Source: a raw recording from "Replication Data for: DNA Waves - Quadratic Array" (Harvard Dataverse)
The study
The authors drive solutions of purified, fluorescently stained DNA by pressure through a square array of fixed micropillars and film them. DNA length, concentration, buffer and pressure vary between recordings. It is cell-free polymer physics: nothing is alive or enzymatically active.

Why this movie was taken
It is one of a series at different nominal pressures, not chosen for what it shows, and may be uneventful. The sample is phage lambda DNA (48.5 kbp), 100 ng/µL in 5x TE with beta-mercaptoethanol (inferred 3%). Single-channel widefield fluorescence, 10x; grey is DNA-bound dye (YOYO-1 per the paper), roughly following local DNA amount and illumination. Pillars (about 18 µm pitch) and walls are dark. About 1.60 µm/pixel (inferred). 225 consecutive raw frames, 21.0 ms apart, 19 ms exposure, cover 1.31 to 6.02 s of a 120 s recording. Contrast is fixed within this movie, gamma 0.8, so brightness cannot be compared with other movies. Pressure switching time and flow direction are not recorded; fluid may pass several pillars between frames, and single molecules are not resolved.

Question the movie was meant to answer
At this pressure, how is DNA fluorescence distributed among the pillars, and does the distribution change over time or space?

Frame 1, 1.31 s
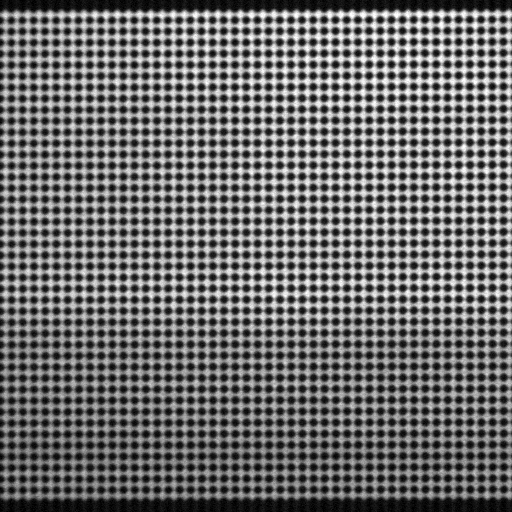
This is a cell-free polymer solution: phage lambda DNA is pushed by pressure between fixed pillars, with no enzymes or living cells acting on it. Each stained molecule is a flexible chain with a contour length of roughly 16-20 µm, comparable to the pillar pitch, but at rest it coils to a micrometre or so. Published overlap concentrations for lambda DNA are about 50 µg/mL [PMC6465312] to 100 µg/mL [PMC10893274], so at 100 ng/µL the coils are just touching or overlapping about two-fold. Flow that squeezes through gaps and shears past pillars can stretch the chains, while thermal motion recoils them. When stretching outpaces relaxation, the chains store elastic stress that can feed back on the flow. The experiment asks whether, at 41 mbar, this leaves the DNA evenly spread or redistributes it.

For now, DNA fills every open pocket, with no empty lanes, sharp fronts or clumps. The equally narrow gaps are not equal, however: those between pillars that follow one another along the channel carry about 14% less signal than those between pillars standing side by side. If flow runs along the channel, the dimmer gaps are the sheltered ones, so they may already hold less DNA. The solution is also about a quarter dimmer toward one side wall, with a soft border nearly two-thirds of the way across. Two companion recordings of this same field, at other pressures, have differently shaped cross-channel profiles, so lighting alone is unlikely; part of the step is probably a DNA-poorer stream.

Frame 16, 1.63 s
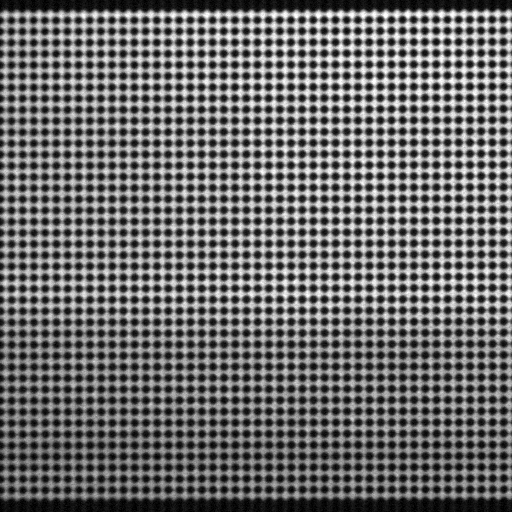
The DNA solution is streaming along the channel while its overall distribution stays the same. Faint DNA-rich and DNA-poor grains, differing from their surroundings by a few per cent, move together down the open lanes between pillar rows at about 140 µm/s, from the slightly dimmer end of the view toward the brighter one. In this third of a second they travel some 45 µm, about two and a half pillar spacings. The grains are probably chance clusters of chains that pass through the depth of the channel together; single molecules are not resolved.

No dense band, depleted lane or build-up against the pillars forms, so what leaves each pocket is replaced by solution of nearly the same strength. An isolated lambda coil relaxes in roughly a tenth of a second in water-like buffer, and crowding slows this. A chain passes one pillar spacing in about 0.13 s, so it is squeezed again about as fast as it can recoil. Coils diffuse less than about a micrometre in this time, so flow does essentially all the transport, and a concentration difference across the channel could persist.

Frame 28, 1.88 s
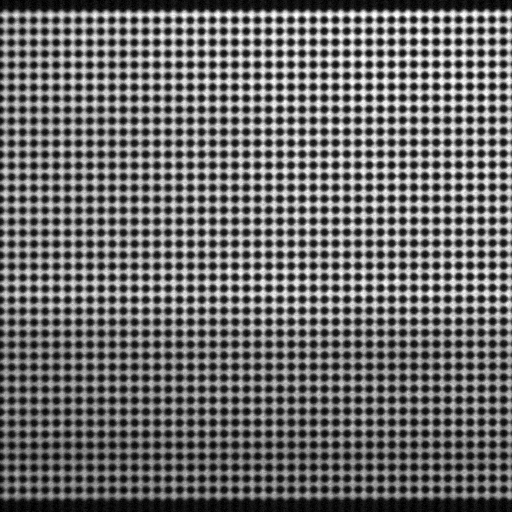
The DNA keeps flowing at about 140 µm/s and again holds its distribution, with no waves, clumps or depleted lanes forming among the pillars. Solution advances roughly two pillar spacings in this quarter-second, yet neighbouring pockets carry similar signal, so any elastic stress stored in stretched chains has not gathered DNA into bands or drained it from the lanes.

The border of the dimmer region stays put to within a fraction of a micrometre, nearly two-thirds of the way to its wall. That steadiness fits two streams, one richer in DNA and one poorer, running side by side along straight lanes. Coils diffuse too slowly to mix them while they cross the view, which takes about six seconds at this speed.

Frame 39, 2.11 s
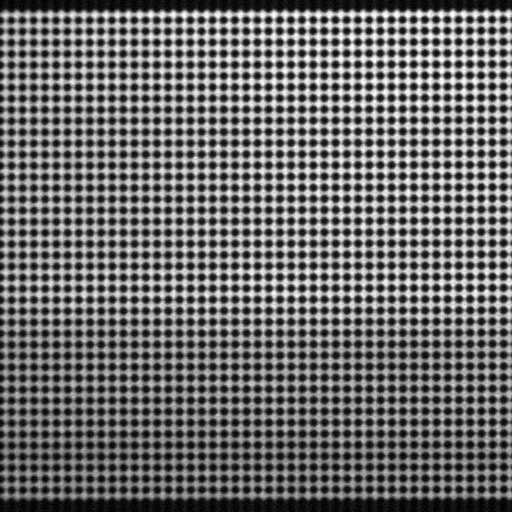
The DNA solution streams on steadily through every pocket, and no waves, clumps or depleted lanes form over this quarter-second. If flow is stretching chains here, the stress they store has not sorted DNA into richer and poorer bands as it has in faster flows. In other pillar arrays, concentration waves in more concentrated lambda DNA appeared only above roughly 3 mm/s [PMC10603618], some twenty times the speed here, so a calm pattern is what this pressure should give.

The border of the dimmer region does not move measurably, and the rows beside it do not brighten. A lamp flickering against the camera readout would sweep a bright or dark band across the whole image, and none appears. A stationary border between richer and poorer streams remains a good explanation.

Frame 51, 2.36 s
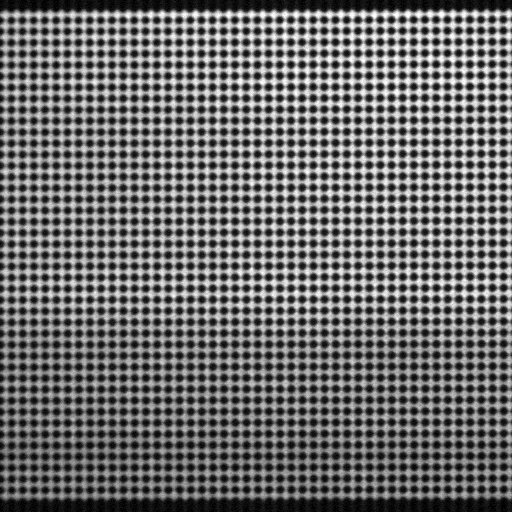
The DNA solution still shows no sorting into bands: neighbouring pockets stay similarly filled while faint DNA-rich and DNA-poor grains ride past them at about 140 µm/s. Near the upstream end, at the soft border, one patch a per cent or two richer than its surroundings is moving downstream. It spans several pillar rows, so it is probably an unevenness brought in with the supply rather than something made around single pillars.

The border itself stays straight and parallel to the walls, within half a micrometre of where it began. Flow along the lanes keeps neighbouring streams separate, since chains have no quick way across a row of pillars except by diffusion, which is far too slow here. If chains are being stretched in the gaps, their elastic stress has not yet produced sideways transport that can be seen.

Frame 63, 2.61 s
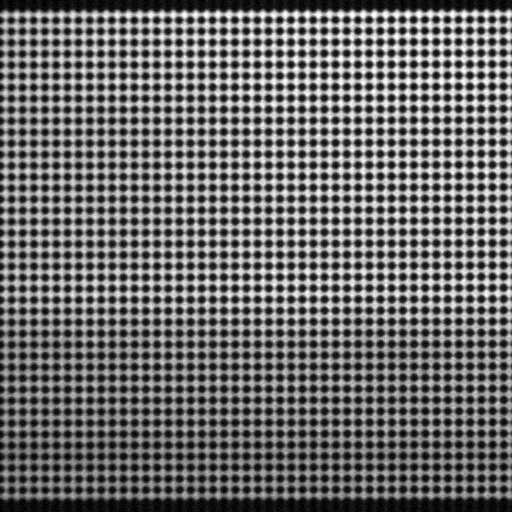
The DNA flows on with no banding: neighbouring pockets remain similarly filled, and no wave or depleted lane grows over this quarter-second. At 140 µm/s through gaps of perhaps 8 µm, the chains feel shear of a few tens per second. With a relaxation time of a tenth of a second or a little more, they are probably partly stretched, but the elastic stress is too weak to move DNA into a visible pattern.

The richer patch at the soft border keeps moving downstream, now about 2.5% above the local average, at roughly 90 µm/s. It lags behind the lane centres, probably because it averages fast lane fluid with slow fluid behind the pillars. The border has not advanced toward the dimmer wall. If anything, it has shifted by under a micrometre the other way, so there is no sideways stream replacing poorer solution.

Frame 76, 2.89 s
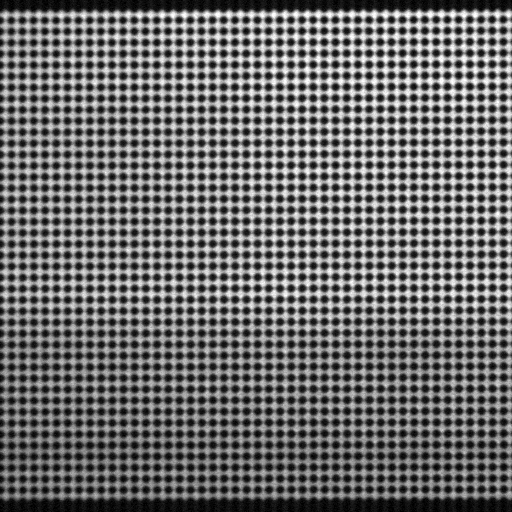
The DNA keeps streaming with the same distribution, every pocket filled and no band or depleted lane developing. The small bright specks in the pockets do travel together down the lanes, so they are carried patches of slightly richer solution and not places where DNA is collecting. One larger patch, a few per cent richer, has come in beside the dimmer wall and moves downstream with the fluid.

No bright rim builds up around the pillars. A lambda chain, if fully stretched, is long enough to drape around a pillar, but any chains that hook there are either too few to see or slip off before they accumulate. The gaps sheltered between successive pillars stay dimmer than the open throats, which is the opposite of adsorption. In other pillar arrays, stable dead zones depleted of DNA form once flow begins [PMC10603618], and these gaps are where such zones would sit.

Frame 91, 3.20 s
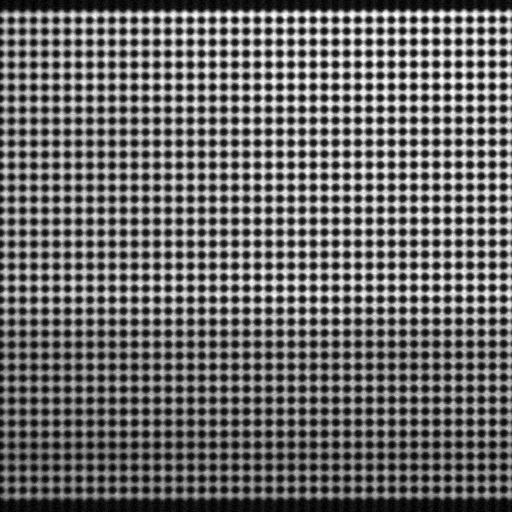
The DNA stays evenly distributed from pocket to pocket while it flows, but the two sides of the soft border do not flow alike. Over the first two seconds, grains in the dimmer lanes just beyond the border have moved at about 160 µm/s, against about 140 µm/s on the richer side. All lanes share the same pressure drop and pillar geometry, so faster lanes probably carry thinner fluid. Fewer chains would lower the viscosity, which supports a real DNA-poor stream, whereas dimmer lighting alone would leave the speed unchanged.

Nearly two seconds is well over ten relaxation times for an isolated lambda coil, though perhaps only several if crowding slows the chains a few-fold. The chains have had time to stretch, and the lack of bands suggests their stress is modest at this speed. The richer patches at the border and beside the dimmer wall have simply moved further downstream without growing into bands.

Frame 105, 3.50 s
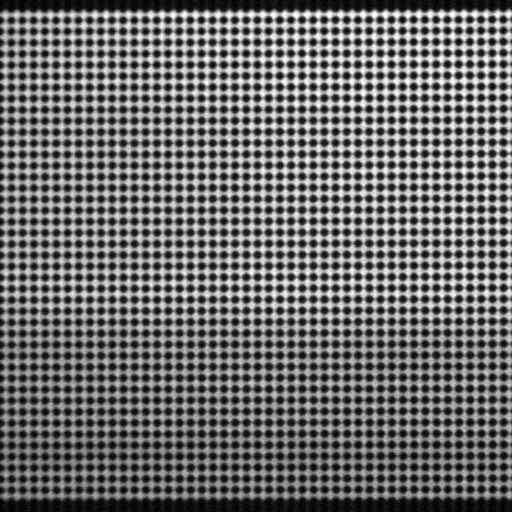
The DNA solution holds its distribution as it flows. Pockets stay evenly filled and no band, clump or depleted lane forms, while fine grain travels down every lane at about 140 µm/s. The patch beside the dimmer wall, about 3% richer than its surroundings, keeps pace at nearly 150 µm/s. It neither spreads visibly nor sticks, as expected when flow outruns diffusion by a wide margin.

The dye signal also shows no clear fading since the first frame, about two seconds ago. Flow has moved the lane contents about 300 µm in that time, more than a third of the view, so many illuminated chains have already been replaced by fresh ones. Steady signal therefore says little about how quickly the dye would bleach.

The border of the dimmer region makes no step toward its wall.

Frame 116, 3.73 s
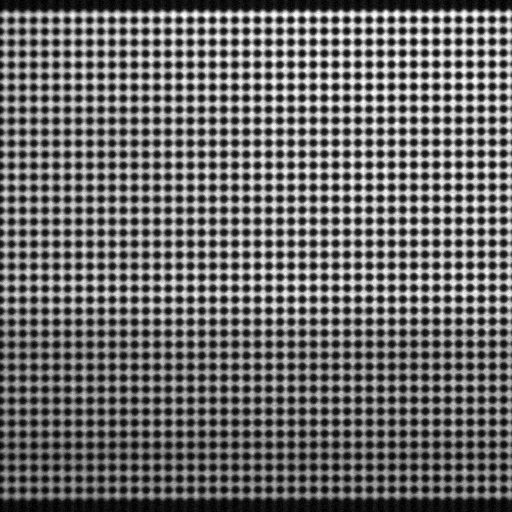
The DNA solution does not visibly change its pattern over this quarter-second, although it advances about two pillar spacings. Pockets stay similarly filled, and the fine grain travels down the lanes without growing or lingering beside a pillar.

Chemistry probably favours an even spread. The salt in 5x TE screens the charge on the DNA backbone to within a nanometre or two, so overlapping coils repel only at close range, but they still resist being crowded together because that costs entropy. To gather DNA into a visible band, flow would have to build enough elastic stress to overcome this osmotic resistance and do so faster than the coils relax. Nothing on the scale of whole lanes suggests that it does here. The sheltered gaps are different: fluid there is nearly stagnant and exchanges slowly, so a persistent shortage of DNA can survive.

The dimmer region keeps its straight, soft border, with no shift toward its wall.

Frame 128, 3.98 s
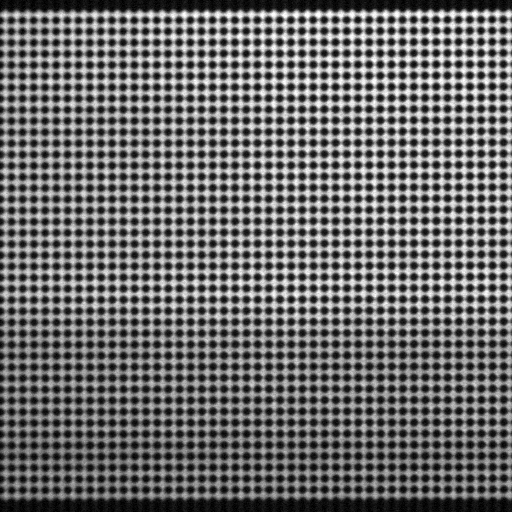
The DNA keeps flowing with the same overall distribution. Pockets on both sides of the soft border stay similarly filled to their neighbours, and no band or clump forms.

The border lies nearly two-thirds of the way across toward the dimmer wall, where it has been since the first frame. Small changes have added up since then, but toward the brighter wall: about 2 µm on average, and about 3 µm near the upstream end. The DNA-poor stream is therefore widening by roughly a tenth of a row. An upstream end that leads is what a slowly changing supply would give, because new solution takes several seconds to cross the view. Flickering light has no reason to respect the flow direction, so the pattern favours a real, slight change in DNA supply.

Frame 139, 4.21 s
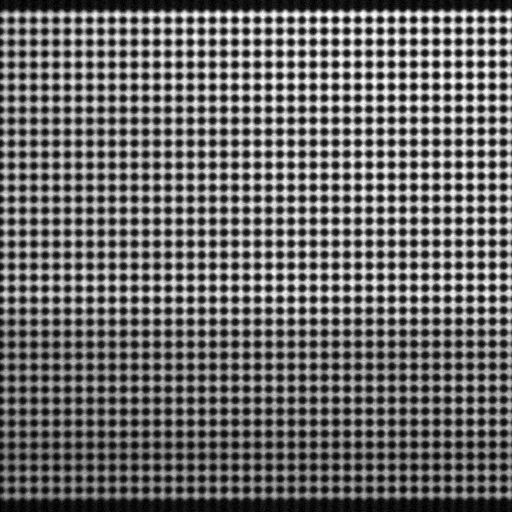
The DNA solution again keeps an even spread among neighbouring pillars as it streams past them, and no band or clump grows. The border of the dimmer region makes no movement in this interval beyond a fraction of a micrometre, and none toward its wall.

The softness of that border is itself informative. It spreads over about five pillar rows, nearly 100 µm, and looks similarly wide along the whole view. Lambda coils diffuse at only about half a square micrometre per second in dilute solution, and more slowly when crowded, so diffusion would need hours to blur a sharp DNA boundary that far. Fluid crosses this view in about six seconds. The two streams must therefore have been blended before they arrived, perhaps at the inlet or during earlier, faster or irregular flow. Smooth flow along the lanes would then carry the soft border through almost unchanged, as seen here.

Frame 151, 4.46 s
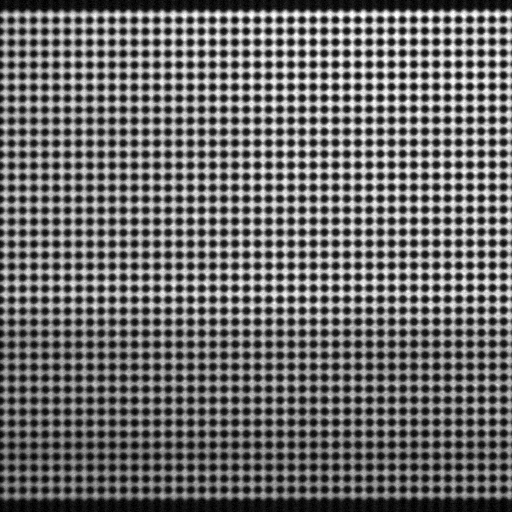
The DNA solution keeps its even spread over this quarter-second as it flows. Neighbouring pockets stay similarly filled, and no wave or depleted lane grows. Nor does a DNA-poor layer visibly open along either side wall. In other channel flows, stretched chains can migrate away from walls, but such layers are often only micrometres thick and build slowly, so they could be lost here in optical blur. Beside the dimmer wall the richer patch is still riding downstream at the speed of the fluid, about a third to half of the way through the view.

One lane behaves differently. About five rows from the dimmer wall, a DNA-rich streak a few per cent above its surroundings creeps along at about 70-75 µm/s, half the speed of its neighbours. Something upstream or within that lane, perhaps trapped debris or locally richer and thicker solution, probably slows it.

The soft border shows no brightening or advance toward the dimmer wall.

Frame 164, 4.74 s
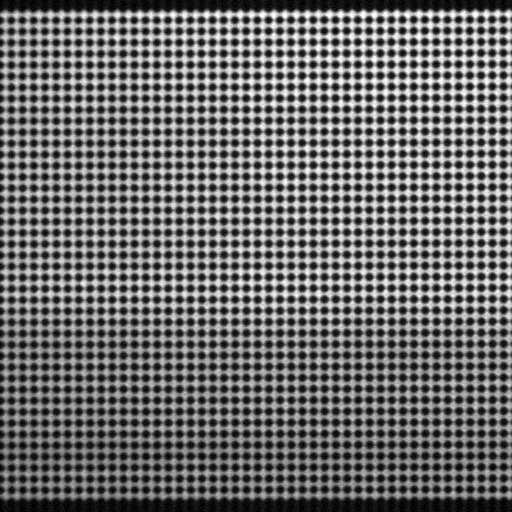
The DNA solution shows no banding over this quarter-second: pockets stay similarly filled while grain streams past at a steady 140 µm/s.

The border's slow change now has a clear direction along the channel. Compared with the first frame, it has moved toward the brighter wall by about 5 µm near the upstream end but by only 1-2 µm near the downstream end. A change in the supply should arrive in just this order, since solution entering when the clip began has travelled only about 480 µm, a little over half the view. The DNA-poor stream is therefore probably widening slightly from upstream. The shift is still less than a third of a row at its largest, so it is a small imbalance between two supplies and not a pattern made by the pillars.

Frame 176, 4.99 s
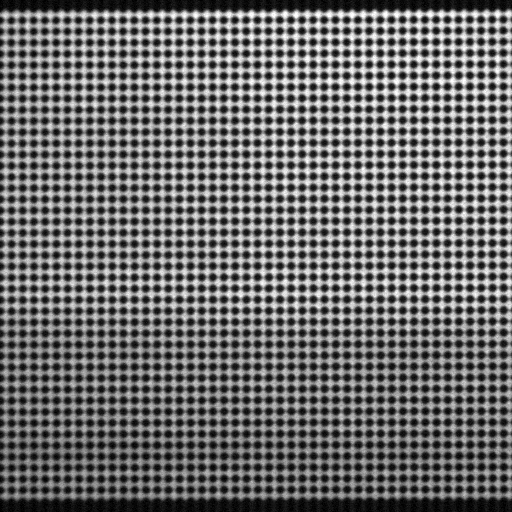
The DNA solution again shows no banding among the pillars as it streams along the lanes. Neighbouring pockets stay similarly filled, even beside the soft border, which lies nearly two-thirds of the way to the dimmer wall. Since the first frame it has shifted only 3-4 µm, toward the brighter wall, so its average sideways speed is about 1 µm/s. Flow along the channel is more than a hundred times faster.

The steady signal fits chains that remain stained, but most of the DNA now in view entered during the clip. Excited YOYO can cut DNA through reactive oxygen, and beta-mercaptoethanol is commonly added to limit this. A chain spends only about six seconds in this field, so damage would have little time to build up. Cut chains would glow much the same in bulk, so the frames cannot confirm that the DNA keeps its full length, and with it its elasticity.

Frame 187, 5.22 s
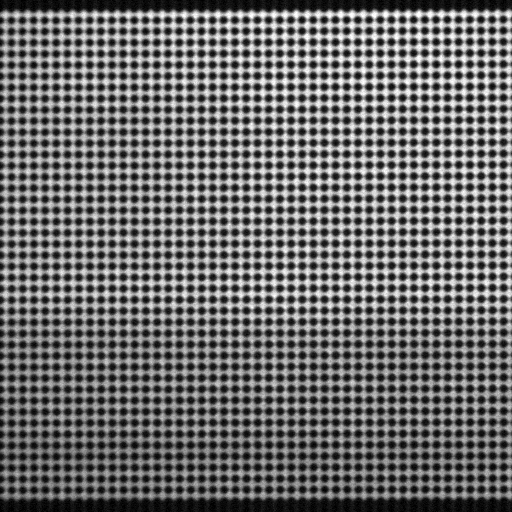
The DNA solution keeps its even spread among neighbouring pockets over this quarter-second, with grain still travelling down the lanes and no band or clump growing. The soft border of the dimmer region makes no step toward its wall.

The dye signal could in principle change without DNA being lost. YOYO sits between base pairs with its light-absorbing axis roughly across the helix, so chains that flow has stretched and aligned may absorb and emit slightly differently from random coils. The dimmer side could then hold chains in a different state rather than fewer chains. I think this unlikely as the main cause: alignment should be strongest in the narrow throats, yet throats and open pockets dim together across the border, keeping almost the same ratio. That shared dimming fits a smooth concentration difference, and the faster flow of the dimmer lanes points the same way.

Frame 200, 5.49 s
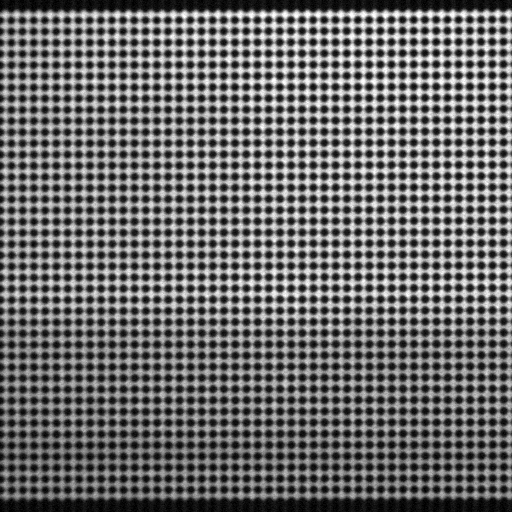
The DNA solution keeps its even spread among neighbouring pillars, and the grain travels steadily along the lanes. Near the upstream end, along the soft border, a patch one to two per cent poorer in DNA is moving downstream at roughly 75 µm/s, part of the slight widening of the DNA-poor stream.

This calm is expected at the speed seen here. About 140 µm/s through gaps of perhaps 8 µm shears the chains at a few tens per second. With relaxation times of a tenth of a second or longer, chains are probably deformed somewhat faster than they recoil, but not by the large margin that makes polymer flow unsteady. In other pillar arrays, streams of semidilute long DNA stayed stable at 53 and 630 µm/s and undulated at 8.2 mm/s [PMC9611613]. Unsteady flow that leaves concentration uniform could still escape notice, but grain speed shows no jumps.

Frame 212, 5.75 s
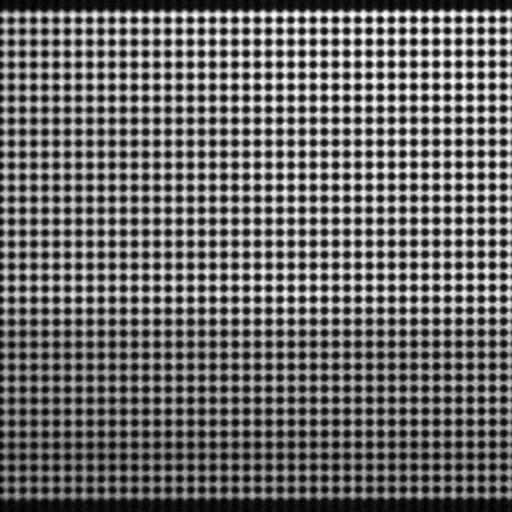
The DNA solution keeps its even spread from pocket to pocket as it flows, and no band or clump grows. One local rearrangement has accumulated, however. In the gaps sheltered between successive pillars, the signal relative to the open pockets has fallen by about half a per cent on the richer side and nearly one per cent on the poorer side since the clip began, while the equally narrow throats have not changed. DNA is therefore probably draining slowly from the near-stagnant fluid there. In other arrays, stable dead zones depleted of DNA form when flow starts [PMC10603618].

Elastic stress can build within a few relaxation times, but a visible concentration pattern also needs DNA to be carried from one region into another. Stretched chains drift only slowly relative to the fluid, so the smallest regions should change first and a pattern spanning many pillars would take longest. About four and a half seconds of calm argues against rapid sorting already under way, but says little about a slow instability, especially as the time since the pressure was applied is unknown.

The border of the dimmer region makes no step toward its wall.

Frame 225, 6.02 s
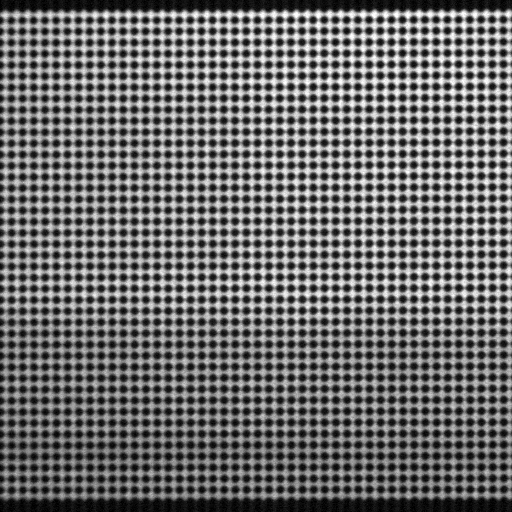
The DNA solution ends the clip still streaming at about 140 µm/s, spread through every pocket, with no wave or clump. The soft border remains somewhat short of two-thirds of the way to the dimmer wall. Over the whole clip it has moved about 4-5 µm toward the brighter wall, a quarter of a row, and slightly more at the upstream end. The poorer stream still flows faster than the richer one.

The signal also rises gently along the channel in the direction of flow. A steady flow through a uniform array should not keep gaining DNA along the way unless chains are being held up or released, and no build-up around pillars suggests either. The same slope appears in recordings of this field at other pressures, so lighting explains it. The step across the channel differs between those recordings, so it is mainly a matter of DNA.

For this 4.7 s window at 41 mbar, then, DNA flows smoothly and evenly from pocket to pocket, beside a poorer stream near one wall and with a slight, slowly growing shortage in the sheltered gaps. A slower or larger pattern could appear later in the recording.

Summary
Lambda DNA chains in this cell-free solution are near their overlap concentration (one to two times it), so flow between pillars can stretch them and store elastic stress. Thermal recoil relaxes that stress, and osmotic resistance opposes crowding. From 1.31 to 6.02 s the solution streams steadily along the channel. Faint DNA-rich and DNA-poor grains ride down the lanes at about 140 µm/s, roughly one pillar spacing per coil relaxation time. This probably deforms the chains, but it produces no waves, clumps or growing bands.

The DNA is not uniform across the channel. A poorer stream runs beside one wall, with a soft border nearly two-thirds of the way across. Its lanes flow about 15% faster, as less viscous fluid would. The border moves only 4-5 µm in 4.7 s, toward the brighter wall, and most at the upstream end, so the supply is probably changing slightly. Gaps sheltered between successive pillars hold less signal than equally narrow open throats, and this deficit deepens slowly.

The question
At nominal 41 mbar, DNA fluorescence is even from pocket to neighbouring pocket. Around each pillar it is lower in the sheltered gaps than in the open throats (about 0.55 against 0.64 of the pocket signal). Across the channel it falls by about a quarter toward one wall. Over time the changes are small: patches of one to a few per cent travel with the flow, the border shifts a quarter of a row, and the sheltered gaps lose half to one per cent of their relative signal. The gentle slope along the channel is the same at other pressures, so it is lighting; the step across it is not, so it is mainly DNA concentration. The clip covers about 4% of the recording, so it cannot exclude later patterns or identify a pressure threshold. In another study, with more concentrated lambda DNA and triangular pillars, waves appeared above roughly 3 mm/s [PMC10603618].

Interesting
1. DNA drains from the sheltered gaps while the open throats stay unchanged. In the same field at 26 mbar, filmed 32-41 s into its recording, these gaps are much emptier (about 0.39 of the pocket signal) and nearly steady. This clip may therefore catch dead zones still forming, as reported in other arrays [PMC10603618]. I am confident of the difference, less so of its cause, since the pressure history is unknown. Filming from the moment pressure is switched on would test it.

2. The dimmer lanes are faster, here and at 26 mbar. A DNA-poor, less viscous stream is the likeliest reason, with good but not complete confidence, because lane geometry could differ slightly. Tracer beads in a uniform DNA solution on the same chip would separate the two.

3. One lane, about five rows from the dimmer wall, carries a DNA-rich streak at half the usual speed. Debris or locally thicker solution could slow it; my confidence in either is low. Flushing with buffer and tracer beads would show whether the obstruction stays with the device.

4. Signal shows no clear loss over 4.7 s, but flow replaces most of the DNA in view during that time, so bleaching and light-induced cutting are not tested. Repeating with flow stopped would test bleaching, and gel sizing of recovered DNA would show whether chains stay full length.

